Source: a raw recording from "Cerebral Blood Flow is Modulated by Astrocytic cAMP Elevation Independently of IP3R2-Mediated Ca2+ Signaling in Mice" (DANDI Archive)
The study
The authors ask whether a rise in astrocyte cAMP changes blood vessel diameter in mouse cortex, and whether that needs calcium release through IP3R2. In test mice, astrocytes carry bPAC, an enzyme that makes cAMP under blue light.

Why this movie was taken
It is one of many recordings, from the control group compared with bPAC mice; what the controls express in place of bPAC is not stated. Female C57BL/6j mouse, 11 weeks, awake; somatosensory cortex from above, one-photon macroscope. Left: fluorescence of Pink Flamindo in astrocytes, brighter as cAMP rises; vessels are dark, single cells are not resolved. Right: smoothed change from the first 18 s (mid-grey none, white brighter, black dimmer; -12% to +12%). Blue light is on from 18.9 to 19.9 s; the even flash then is light leaking into the camera. The clip is an excerpt (raw frames 231-830 of 1600), 0 to 119.2 s, 150 frames, 4 raw frames averaged in each (about 0.8 s per frame). Blood volume, movement and bleaching also change brightness; motion and bleaching are uncorrected. Scale not recorded; the view may be rotated or mirrored.

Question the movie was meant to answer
In a control mouse, does brightness over the cortex or vessels change after the blue-light pulse, and if so when and where?

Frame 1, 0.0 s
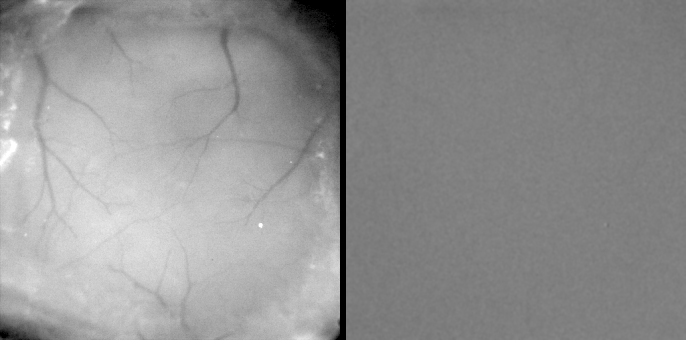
Astrocytes fill the cortex beneath this window and wrap its vessels with their endfeet, so they sit between neurons and blood supply. In these cells, receptors coupled to Gs, such as those for noradrenaline, normally drive adenylyl cyclases to make cAMP, and phosphodiesterases remove it. Pink Flamindo reports their summed cAMP as a diffuse glow. The branching surface vessels stand out dark because they hold no sensor and their haemoglobin absorbs light; arteries and veins cannot be told apart with confidence here. Smooth muscle sets arterial diameter, and any dilation would add absorbing blood and dim the signal, whatever cAMP does.

The coming blue pulse would switch on bPAC in test mice. This control presumably lacks it, so the pulse tests what light does by itself: in other work, blue light alone can dilate cortical vessels, and mApple-based red sensors can photoswitch. The awake mouse may also change its own arousal, blood flow or cAMP.

For now the cortex is at rest, about 19 s before the pulse. The change map is almost uniformly mid-grey, with no vessel pattern, so cAMP signal and blood volume sit close to their baseline average. The tiny bright-dark pair at the bright speck fits a slight shift of the brain, not local signalling.

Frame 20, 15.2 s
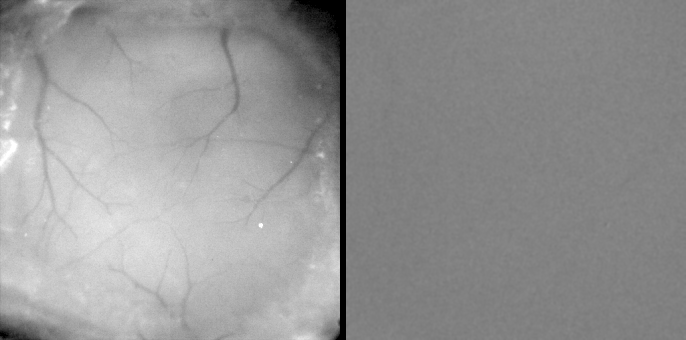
The vessels and their blood fluctuate spontaneously before any blue light arrives. From about 8 to 11 s several trees lighten together, most at 8.8 to 9.6 s, when most trunks lose roughly a tenth of their darkness relative to the tissue. The tissue between them brightens too, by 0.4 to 0.8%, and stays bright until 12 s, after the vessels have recovered. By 13.6 s it has fallen about 1% again, and by 15.2 s the map is nearly flat.

Less absorbing blood, first in the surface vessels and then in the tissue, fits this order; the trigger could be smooth muscle tone (vasomotion) or a pressure change as the awake mouse moves. The brain does slip very slightly at 8 s, and the window margin brightens. Defocus is a poor explanation for the trunks, because it should widen them as it lightens them, and their widths hardly change. An astrocyte cAMP rise would not explain lighter vessels and would probably not clear within two seconds.

Vessel and tissue signals therefore need no blue light, so any response to the pulse must be larger, longer or clearly timed to it.

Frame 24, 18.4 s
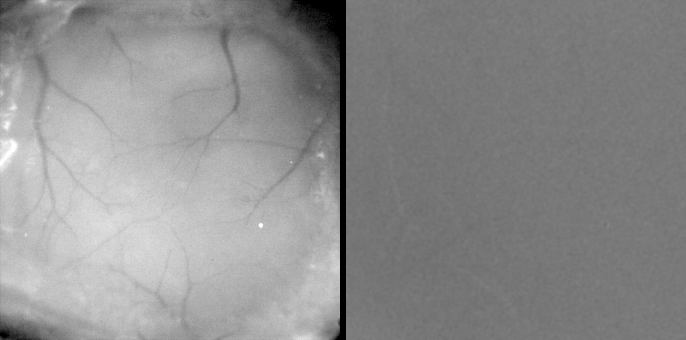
The cortex is still running on its own, just before the pulse, and its vessels fluctuate again, this time in the opposite direction. At 16.0 s most trees are darker together, their trunks by roughly 5% of their own contrast. The trace fades over the next second or so, and by 18.4 s the large vessel near one margin and a few branches look faintly lighter instead. A small swing in blood content, from smooth muscle tone or pressure in the awake animal, would fit.

The tissue between vessels also dims by roughly 1% between 15.2 and 16.0 s and stays there. Such an abrupt, even drop is unlikely to be astrocytes clearing cAMP or bleaching alone. An unsteady lamp is also unlikely: in a recording of this same mouse under anaesthesia the tissue signal varies by only about 0.1% before the pulse, against about 0.5% here. More blood in the tissue, or movement of the awake animal, is the better guess. The pre-pulse level is therefore slightly below the baseline average, so a later 1% offset would not by itself be a light response.

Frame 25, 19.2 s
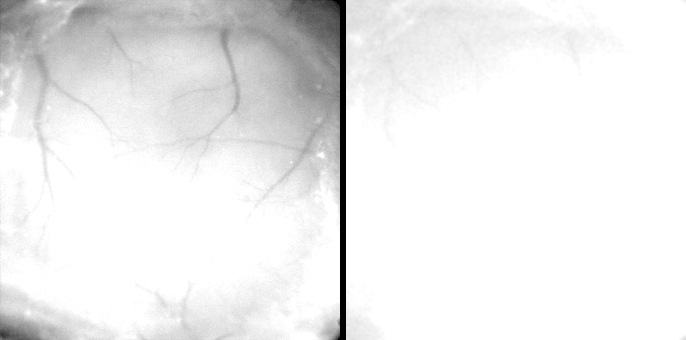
The cortex is now receiving the blue pulse, and nothing about astrocyte cAMP can be read while it lasts. The whole field jumps within one frame, saturating much of the image and pushing the map past +12%, which is light leaking into the camera rather than Pink Flamindo responding. The flash is not spatially even, being weaker toward one side of the window, probably because of how the beam falls.

In that weaker region, vessels brighten less than the tissue around them. A plain added haze would do the opposite, giving dark vessels the larger fractional rise, so some of the extra light has probably passed through tissue and been absorbed by haemoglobin, which absorbs blue strongly. This is not evidence of dilation: the vessels still visible show no obvious change in width.

Any photoswitching of the sensor would be hidden here too. The test begins once the light is off, when a true response must outlast the pulse.

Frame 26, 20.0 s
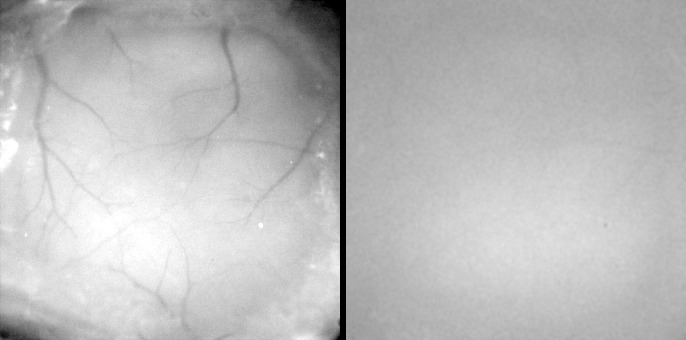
The cortex is coming out of the pulse with no sign yet of a vascular response. The major vessels keep the same width and course, and their trees leave almost no pattern on the map, where dilation should have drawn dark, branching lines.

The tissue is still brighter than baseline, by roughly 4-5% toward the margins and 7-8% in a broad patch where the flash was strongest. That pattern follows the illumination rather than vessels or any anatomical territory. Some of it is leftover pulse light, since one raw frame of the pulse probably falls in this average; but one in four would leave about a quarter of the flash, and some 40% remains, so part of the glow seems to outlast the light.

Photoswitched Pink Flamindo, fluorescing more without any cAMP change, would also follow the beam; the related mApple-based sensor R-GECO1 relaxes from blue-light activation with a half-life of 0.6-0.9 s (PMC3586699). A genuine astrocyte cAMP rise cannot be excluded from one frame, but it should last: in a bPAC mouse from this study the tissue is still about 17% brighter 12 s after the pulse.

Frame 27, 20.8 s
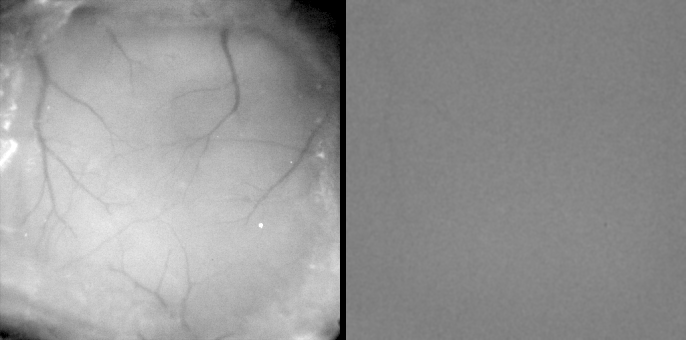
The cortex has lost nearly all of its post-pulse brightness within one frame, so the glow at 20.0 s was not a sustained rise in astrocyte cAMP. The broad patch falls from 7-8% to less than 1% above baseline, and the tissue evens out. Phosphodiesterases would be unlikely to clear a cAMP rise that fast.

The small remainder, about 1% above the pre-pulse level, still has the shape of the beam: strongest where the flash was strongest. That favours an afterglow of the illuminated sensor, such as photoswitched Pink Flamindo relaxing, over blood volume or slow signalling, neither of which should copy the beam. The same mouse under anaesthesia, given 3 s of blue light, shows a glow that clearly outlasts the light and shrinks to about a third every 0.8 s, as a rapidly reversing photoproduct would; light leaking into the camera would stop at once.

The vessels keep their width. Only a very faint dark trace follows the large tree near one margin, no stronger than the pre-pulse fluctuations, so no dilation is established. Blue light can dilate arterioles in naive mice (PMC5290324), but any such response would probably need another second or more to show here.

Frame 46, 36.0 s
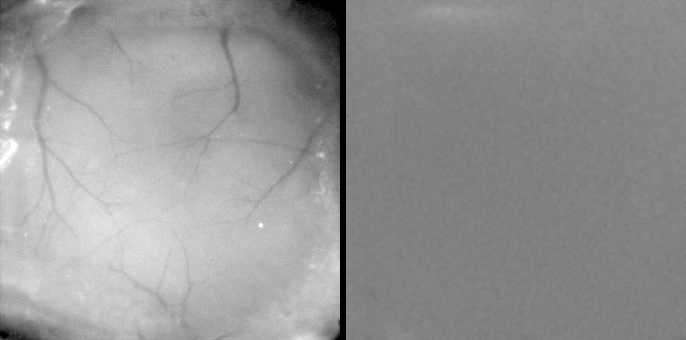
The cortex shows no sustained astrocyte cAMP rise in the 16 s after the pulse. The slight excess in the tissue is gone by 21.6 s, and the tissue then wavers within about 1% of baseline, dipping around 32-34 s and recovering by 36.0 s, without a local focus. In a bPAC mouse from the same study it stays 15-19% up over this period.

The vessels do change, but in the opposite direction from dilation. The trees lighten from 23.2 to 29.6 s, most at 26.4 to 27.2 s, when most trunks lose roughly a tenth of their contrast without a clear change in width; around 31-32 s they are slightly darker instead, and by 36.0 s the pattern has gone. Less absorbing blood would fit. The brain also slips slightly from about 25 s and springs back by 28.8 s, so the mouse probably moved.

The episode resembles the one at 8-11 s but lasts about twice as long. Timing makes it more than a curiosity: in another awake recording of this mouse and in two other awake controls, vessel contrast also falls between about 26 and 30 s, whereas under anaesthesia it does not. A delayed response to the pulse, perhaps through arousal or movement, is therefore plausible, though one pulse per recording cannot prove it.

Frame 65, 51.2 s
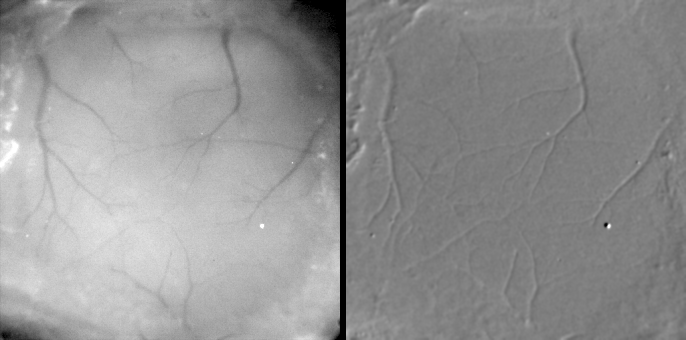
The cortex has shifted sideways, while its vessels go on fluctuating and its astrocytes show no separate response. After small jitters at 38-40 s, between 41.6 and 42.4 s every vessel tree abruptly gains one bright and one dark edge, and the bright speck gains the opposite pair. Dark vessels and a bright object moving the same way, by about a quarter of a trunk's width, would do exactly this. Structures at the window margin move about as far, so the head and window probably moved together, perhaps as the awake mouse changed posture. The offset then holds through 51.2 s.

These edges are therefore not dilation or constriction. Once the shift is allowed for, the vessels still darken by several percent of their contrast around 46-47 s and lighten again by 51 s, without widening; the tissue falls from nearly 1% above baseline at 45.6 s to slightly below by 50 s. This looks like another slow swing in blood content.

Movement often comes with arousal, but in other work a brief startle gave no detectable astrocyte cAMP rise, and only prolonged vigilance did (PMC6981284). The tissue staying within about 1% of baseline is consistent with that.

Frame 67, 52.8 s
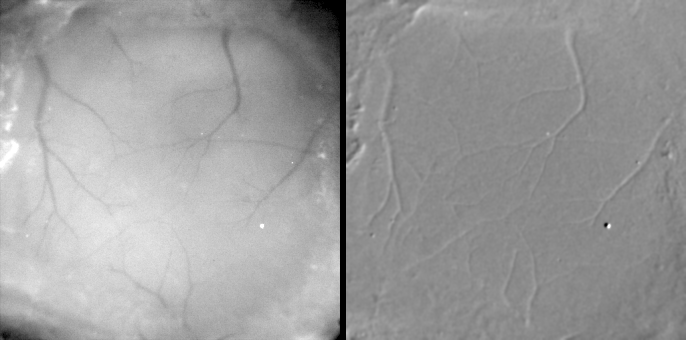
The vessels lighten and the tissue then brightens, as if the cortex briefly held less blood. Trunks and side branches lose roughly a tenth of their contrast by 52.0 to 52.8 s, with almost no change in width, while the tissue rises evenly by about 1.2% between 51.2 and 52.8 s. The rise has no centre and does not spread from any vessel or patch of tissue, and the window margin lightens too, probably because scattered light from the brain reaches it. A cAMP rise in astrocytes would more likely build over several seconds and would not lighten the vessels.

A change in the lamp alone should scale vessels and tissue equally, so it does not explain the loss of vessel contrast; in the same mouse under anaesthesia the signal makes no such steps. A brief, widespread fall in blood content, perhaps driven by muscle tone or pressure in the awake mouse, is likelier.

The paired edges of the trunks and speck persist, so the brain is still displaced. Over 30 s after the pulse, nothing here points to a delayed light response.

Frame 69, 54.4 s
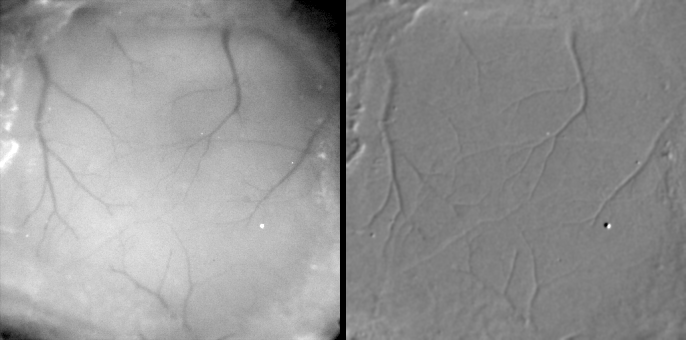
The vessels darken relative to the tissue, and the tissue loses the roughly 1% it gained at 52.8 s, mostly between 53.6 and 54.4 s. More blood would do both, since haemoglobin absorbs the astrocytes' fluorescence. The order supports it: the side branches are already more than 10% above their usual contrast at 53.6 s, while the tissue is still bright, and the tissue follows within a second. Smooth muscle relaxing, or a pressure change in the awake mouse, could supply the blood.

The branches darken without becoming narrower and no trunk becomes wider. Sharper focus should narrow a vessel as it deepens it, so refocusing is a poor explanation. Visible dilation of the trunks is not established either; the extra absorption may come from changes too small to resolve or from the density of red cells.

A rise and fall this brief and even is a poor fit to astrocyte cAMP. The bright speck keeps its paired edges, so the sideways displacement remains. Over 34 s after the pulse, this looks like another spontaneous fluctuation, not a response to light.

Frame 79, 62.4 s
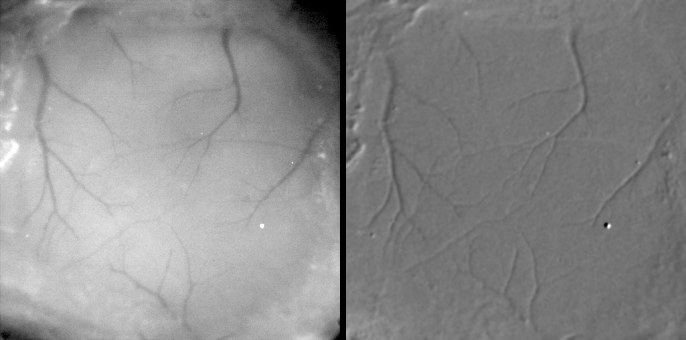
The vessels keep fluctuating around their displaced position, with no visible dilation. The side branches and trunk of the large tree near one margin reach nearly a fifth above their usual contrast at 56.0 s, fade by 60.8 s, and darken as strongly again by 62.4 s. The tissue follows each phase: it sinks to about 0.8% below baseline at 57.6 s, recovers by 60.8 s, and is falling again, by over 1%, at 62.4 s. Blood content rising, falling and rising again fits both. These dark phases, with the one at 47 s, are 6 to 9 s apart, close to the roughly 0.1 Hz swings in arterial muscle tone (vasomotion) known from other awake cortex.

Slight refocusing cannot do this, because vessel widths hold within a few percent while darkness swings by tens of percent. Movement-driven pressure changes remain possible.

Astrocyte cAMP shows no build-up: the tissue only rises and falls with the blood, without a focus. The speck's paired edges are unchanged, so sideways movement explains little of this. Similar swings preceded the pulse, so more than 40 s after it they are probably spontaneous.

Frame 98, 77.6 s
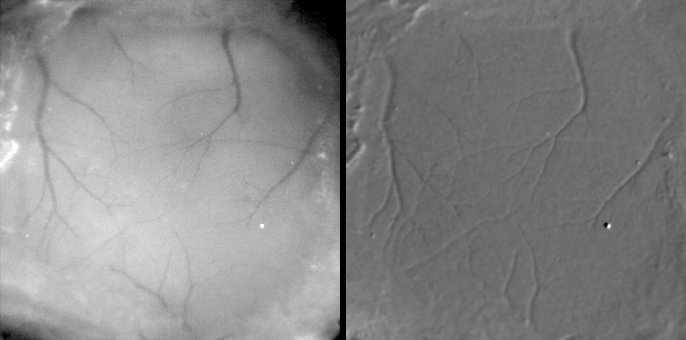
The vessels continue their slow swing, and the tissue settles at a dimmer level. The side branches of the large tree stay dark to about 63 s, lighten by 66 to 68 s, darken again at 69.6 s and are lightest at 76.0 s. The tissue follows about a second behind the main dark phases, sinking to 1.9% below baseline at 64.0 s, nearly recovering at 68.0 s, then falling back to 1.8% below at 70.4 s and lying there for most of 72.8 to 75.2 s. Dark phases at 47, 56, 62 and 70 s are 6 to 9 s apart, so a vasomotion-like rhythm is now more plausible, although four cycles are few.

Surface vessels filling first and the small vessels of the tissue next would give this order. Vessel widths hardly change, so refocusing does not explain it.

The average level, about 1.4% below baseline, is more than bleaching is likely to cost: the same mouse under anaesthesia loses only about 0.5% by this time. More blood in the tissue is a reasonable guess, and a small fall in cAMP cannot be excluded. The speck and trunks keep their paired edges. Nearly a minute after the pulse, no delayed light response stands out.

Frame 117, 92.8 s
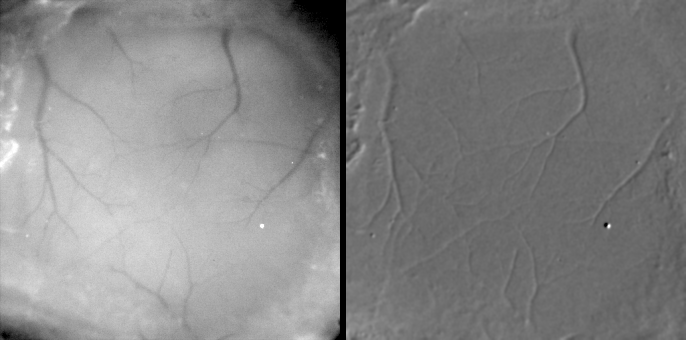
The cortex stays in its dimmer state, with weak spontaneous fluctuation and no rise in astrocyte cAMP more than 70 s after the pulse. The tissue swings between about 1.0 and 2.4% below baseline, with low points at 84.0, 88.0 and 91.2 s and brighter moments at 85.6 and 89.6 s. Bleaching cannot reverse, so it cannot make these swings, and the same mouse under anaesthesia loses only about 0.7% by this time; a larger blood content in the tissue is the likelier reason for most of the lasting deficit, and a small, widespread cAMP fall cannot be excluded.

The vessels fluctuate less than before and faster, every 3 to 4 s, without the clear 6 to 9 s cycle seen up to 70 s. In awake mice vasomotion does come and go in bouts (PMC12361817), which may be what is happening here. The side branches of the large tree near one margin lie close to their usual contrast for most of the interval and are lighter by 92.8 s.

The trunks and speck keep their paired edges, so the displacement persists, and no trunk widens or narrows.

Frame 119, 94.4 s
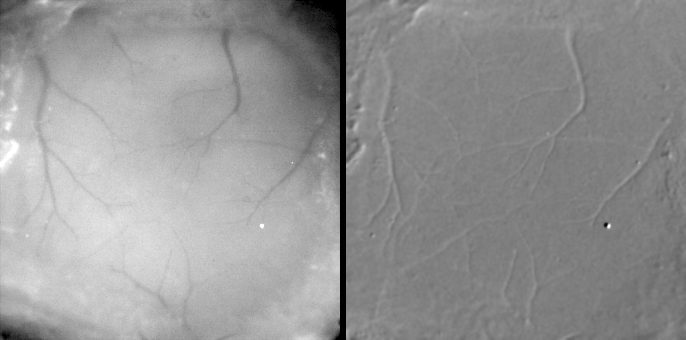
The cortex brightens evenly by about 2% in 1.6 s, returning to baseline, and its vessels lighten with it. By 93.6 s the trunks have lost roughly a tenth of their contrast and the side branches of the large tree near one margin up to a fifth, with trunk widths unchanged; the tissue is then only halfway up and completes its rise by 94.4 s. Less blood, leaving the surface vessels first and the tissue next, fits this order, as it did at 52.8 s. The brain also slips very slightly, so the awake mouse may have moved.

The rise has no focus, does not spread from any vessel, and lightens the window margin too. Astrocytes making cAMP would be a poor explanation for so abrupt and uniform a change, which would not lighten the vessels, and at about 75 s after the pulse it has no timing link to the light. A lamp change alone would not alter vessel contrast.

The near-full recovery shows that most of the dimming since about a minute was reversible, leaving bleaching a small part of it. The trunks and speck keep their paired edges.

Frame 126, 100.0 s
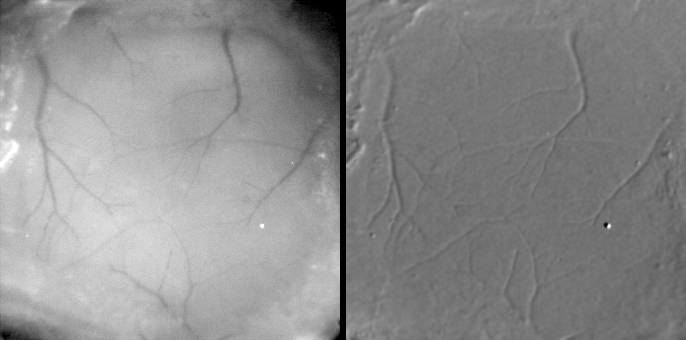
The cortex loses most of the brightness it gained at 94.4 s, with no sign of a sustained rise in astrocyte cAMP 80 s after the pulse. The tissue dips to about 0.7% below baseline at 96.8 s, recovers by 98.4 s, then dims evenly by roughly 1% to 100.0 s. So abrupt and widespread a fall is hard to attribute to astrocytes clearing cAMP; slightly more absorbing blood is likelier.

The vessels support this. From their lightest at 93.6 to 94.4 s, the trunk and side branches of the large tree near one margin have returned to their usual contrast or a little darker by 100.0 s, as in the dimming at 54.4 s, and the long oblique branch has turned from lighter than usual to clearly darker. Widths hardly change, so a small rise in blood content links vessels and tissue better than refocusing does.

The trunks show no widening, and their persistent paired edges mean the brain remains displaced.

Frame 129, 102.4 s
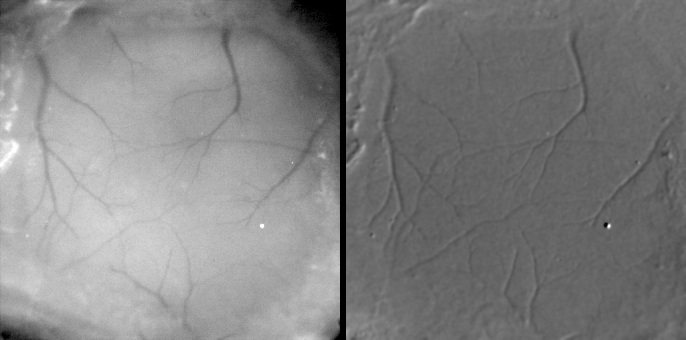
The cortical vessels now probably hold more blood, in the clearest swing of this kind since the brain shifted. Between 100.8 and 102.4 s, side branches of the large marginal tree, the thin vessels joining it to neighbouring trees and a long oblique branch are all dark; the oblique branch, already deep at 100.8 s, reaches about a third above its usual contrast, and most others 10 to 20%. Meanwhile the tissue dims by a further 1.4%, to about 2.5% below baseline. Extra haemoglobin would absorb fluorescence in both places and most where vessels run; weaker excitation alone would not darken vessels more than tissue.

Smooth muscle relaxing is one possible cause: in other awake mice, locomotion strongly dilates cortical arteries (PMC7556878). But no trunk becomes measurably wider, so dilation itself is not shown. Refocusing is unlikely, because the branches deepen without narrowing. The speck's paired edges are unchanged, arguing against a new sideways shift.

A widespread cAMP fall could dim the tissue but would not explain the vessel pattern. More than 80 s after the pulse, this is probably spontaneous.

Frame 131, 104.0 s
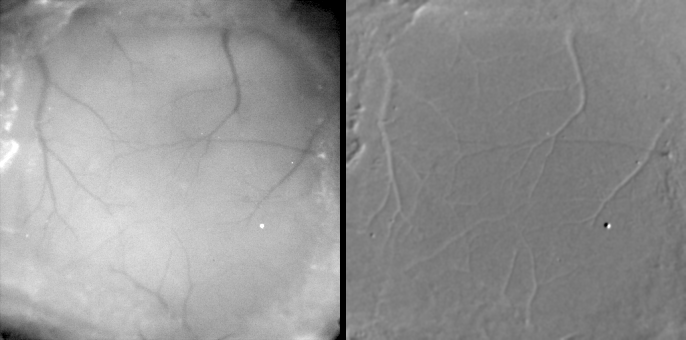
The cortical vessels reverse the swing of the previous note within 1.6 s. At 103.2 s the side branches of the large marginal tree are already lighter than usual and the oblique branch has lost its extra darkness; by 104.0 s these and the trunks have 11 to 18% less contrast than usual, while the tissue has risen by about 2%, back to near baseline. Less haemoglobin would brighten both, most where vessels run.

Defocus does not fit, because the lighter vessels are not broader. Almost every tree switches together, probably including veins, which have little muscle to constrict this fast, and the brain slips slightly sideways at the same moment. A pressure change as the awake mouse moves therefore fits better than constriction alone.

The thin vessel crossing between two trees does not follow: it keeps darkening to about 30% above its usual contrast at 103.2 s and stays there at 104.0 s. Blood may reach or leave it later than the trees, as in a vein downstream or one outside the same supply. An astrocyte cAMP rise would not explain vessels lightening more than tissue.

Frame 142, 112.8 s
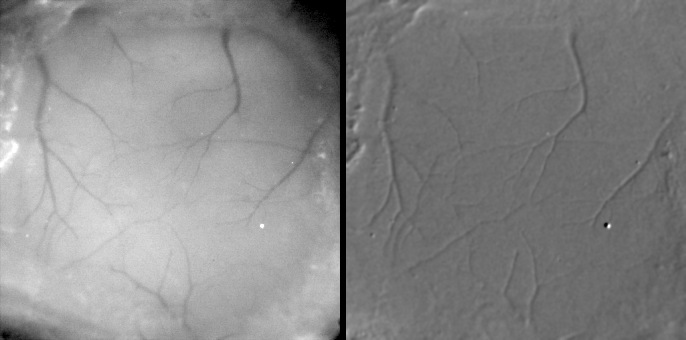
The cortical vessels swing back toward darker, and astrocyte cAMP still shows no sustained rise. Side branches of the large marginal tree darken slightly by 106 to 108 s, fade by 109.6 s, then darken more clearly at 111.2 s and begin to ease at 112.8 s. No trunk widens. The tissue repeats the same sequence about a second later: about 0.6% below baseline at 107.2 s, 0.6% above at 110.4 s, and 1.7% below at 112.8 s.

That order, branches dark at 111.2 s before the tissue reaches its low, is what blood arriving through the surface vessels and then filling the tissue would produce. The oblique branch deepens with the tissue, reaching about 40% above its usual contrast at 112.8 s. The vessel crossing between two trees is later still: it is unremarkable at 111.2 s and only starts to darken at 112.8 s. A delay of a second or two along the vascular network fits this better than vessels at different depths passing through focus, since none of the main vessels broadens as it fades.

Repeated swings within seconds, over 90 s after the pulse, probably reflect spontaneous blood flow and movement.

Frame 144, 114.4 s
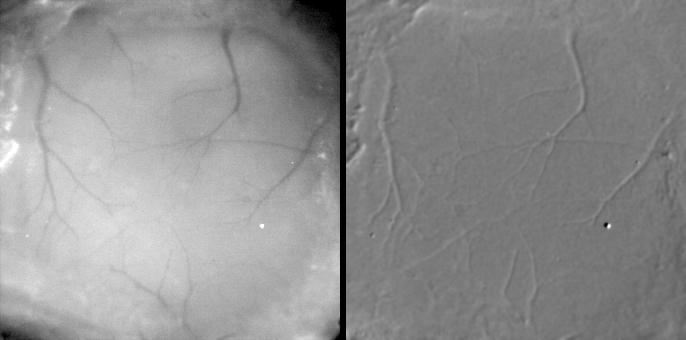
The cortical vessels reverse again, in an order that suggests blood leaving them one after another. The side branches of the large marginal tree and the long oblique branch fade from their 111 to 113 s darkness while the tissue is still dim at 113.6 s; by 114.4 s they are 10 to 20% lighter than usual, and the tissue has brightened evenly by about 1%. The vessel crossing between two trees does the reverse, darkening from 112.8 s to about 25% above its usual contrast at 114.4 s, as it did when the trees lightened at 104.0 s.

This apparent opposition is a delay: the crossing vessel repeats the trees' dark phase roughly two seconds later, which in so quick a swing puts it nearly out of step. A vein filling after the arteries and tissue is one possibility, but its type cannot be told here. Tilt or focus is less likely, because the fading branches do not broaden.

The even tissue rise fits less absorption by blood better than astrocytes making cAMP. The trunks and speck keep their paired edges, so the sideways displacement persists. Nearly 95 s after the pulse, nothing links this to the light.

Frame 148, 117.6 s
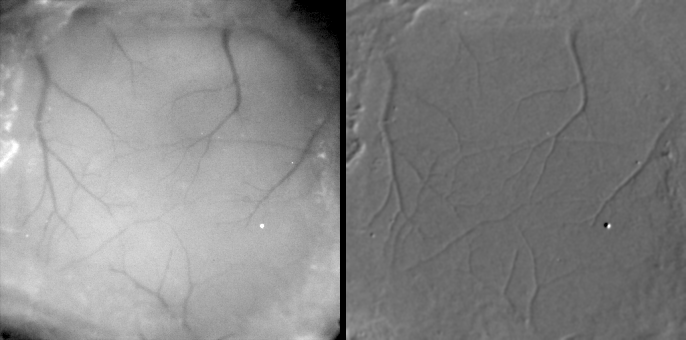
The cortical vessels swing back toward darker, and the tissue dims as fast as it did before 112.8 s. The tissue peaks at 115.2 s, slightly above baseline, then falls evenly by roughly 2% over the next 2.4 s. From 116.0 s the side branches of the large marginal tree darken to about a tenth above their usual contrast, and by 117.6 s the long oblique branch is a third above, without clear widening of any trunk.

The vessel crossing between two trees loses the extra darkness it had at 114.4 s, again following the trees' earlier phase with a delay of about two seconds. Rising blood volume explains both the vessels and the tissue: the branches darken at 116.0 s, when the tissue has barely begun to fall. A widespread cAMP fall could add to the dimming but would not darken the vessels.

The speck's paired edges persist, so there is no new sideways shift. Nearly 98 s after the pulse, this control still shows spontaneous swings, with no clear light-evoked cAMP rise or dilation.

